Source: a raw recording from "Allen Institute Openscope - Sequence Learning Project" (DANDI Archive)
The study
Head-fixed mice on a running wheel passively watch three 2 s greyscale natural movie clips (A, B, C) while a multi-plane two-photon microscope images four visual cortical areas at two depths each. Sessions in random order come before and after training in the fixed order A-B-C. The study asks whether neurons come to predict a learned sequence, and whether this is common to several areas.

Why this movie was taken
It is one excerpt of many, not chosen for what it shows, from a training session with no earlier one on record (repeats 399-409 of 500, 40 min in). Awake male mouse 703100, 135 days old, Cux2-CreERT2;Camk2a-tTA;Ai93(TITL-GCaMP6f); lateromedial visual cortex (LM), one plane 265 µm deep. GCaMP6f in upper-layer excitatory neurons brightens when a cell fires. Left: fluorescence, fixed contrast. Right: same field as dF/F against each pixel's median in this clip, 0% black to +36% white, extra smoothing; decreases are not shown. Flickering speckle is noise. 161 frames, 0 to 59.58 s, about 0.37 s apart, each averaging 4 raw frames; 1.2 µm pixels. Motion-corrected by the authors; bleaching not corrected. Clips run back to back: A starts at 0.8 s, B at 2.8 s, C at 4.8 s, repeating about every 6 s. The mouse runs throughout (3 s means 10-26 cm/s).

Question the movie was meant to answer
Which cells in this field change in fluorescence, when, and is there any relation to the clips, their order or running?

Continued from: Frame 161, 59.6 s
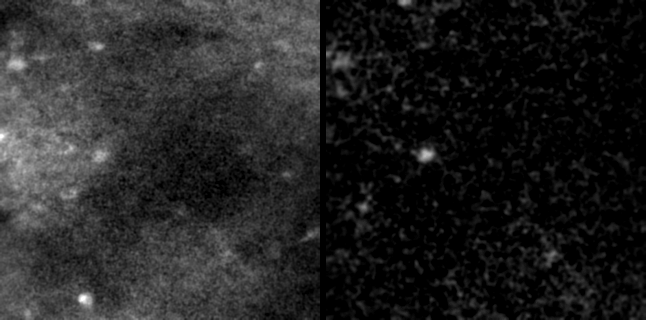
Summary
This patch of LM works through a sparse, changing set of excitatory neurons within diffuse neuropil calcium. GCaMP6f reports probable bursts that rise within one or two samples and usually fade in about 1 to 2 s as spiking stops and calcium clears. Many bursts were irregular: a cell toward the right of mid-field dominated late in A once (8.6 s), the ring-shaped neuron fired in B, C and A (27.6 to 31.7 s, 37.6 s), a right-edge neuron burst around A's onset (37.2 s) and in B (40.2 s), and the brightest soma had two whole-cell bursts (37.2 and 38.7 s).

Against this, some activity kept its place in the cycle. Diffuse calcium peaked within about 0.6 s of A's onset and was low near the A-to-B change in all ten cycles, though its strength varied and other rises occurred. A neuron touching the brightest soma was active at eight of ten C-to-A changes, and sometimes near the end of B.

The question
Largely answered for the clips, not for their order or running. Several neurons fired at a preferred phase, though never in every cycle: a left-edge cell about 1.3 s into A (14.2, 26.1, 32.0 s), a small soma late in A (8.6, 26.4, more weakly 32.4 and 50.6 s), a compact soma as B became C (4.8, 10.8, 16.8, 58.8 s), a left neuropil soma at C's onset (17.1, 23.1, 46.9 s) and a lower right cell early in A (7.4, 13.4, 19.4 s, weakly later). With a few responses per cell these remain candidates. The shared rise is better supported: neuropil in V1 responds more reliably than nearby somata [PMC5519560]. The tissue did not shift sideways by more than about half a micrometre and resting cells kept their shape, so focus is an unlikely cause.

Fixed order cannot separate clip preference from prediction in this movie. Running, known as 3 s means between 10 and 26 cm/s, showed no clear relation to diffuse fluorescence or to the active area, but twenty averages are too few and too coarse to rule one out.

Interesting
1. The neuron touching the brightest soma may signal the end of clip C or B rather than expect A. A cell in the same place fired at the end of C in eight of ten cycles in a fixed-order recording four days later. In a later random-order recording of this field it fired at the end of some C and B clips, once with grey following. Confidence that it is a separate, clip-linked cell is high; that it does not predict A is moderate, as the clear random-order responses were few. A full random-order session would test this.

2. The ring-shaped neuron has changing partners. Its active neighbour at 29.4 s lies on the other side from the one at 0.0 s. This could mean shifting local ensembles or chance; confidence that the neighbours differ is high, that it matters low. Correlations over all 500 repeats, with neuropil removed, would test it.

3. The right-edge neuron's process lights with its soma (37.2 and 40.2 s), then dims first at 37.6 s. Spikes may invade a proximal dendrite that clears calcium faster. Confidence is moderate, because the soma's signal reaches the display limit, which hides its early decay. Faster imaging with unclipped intensities would test it.

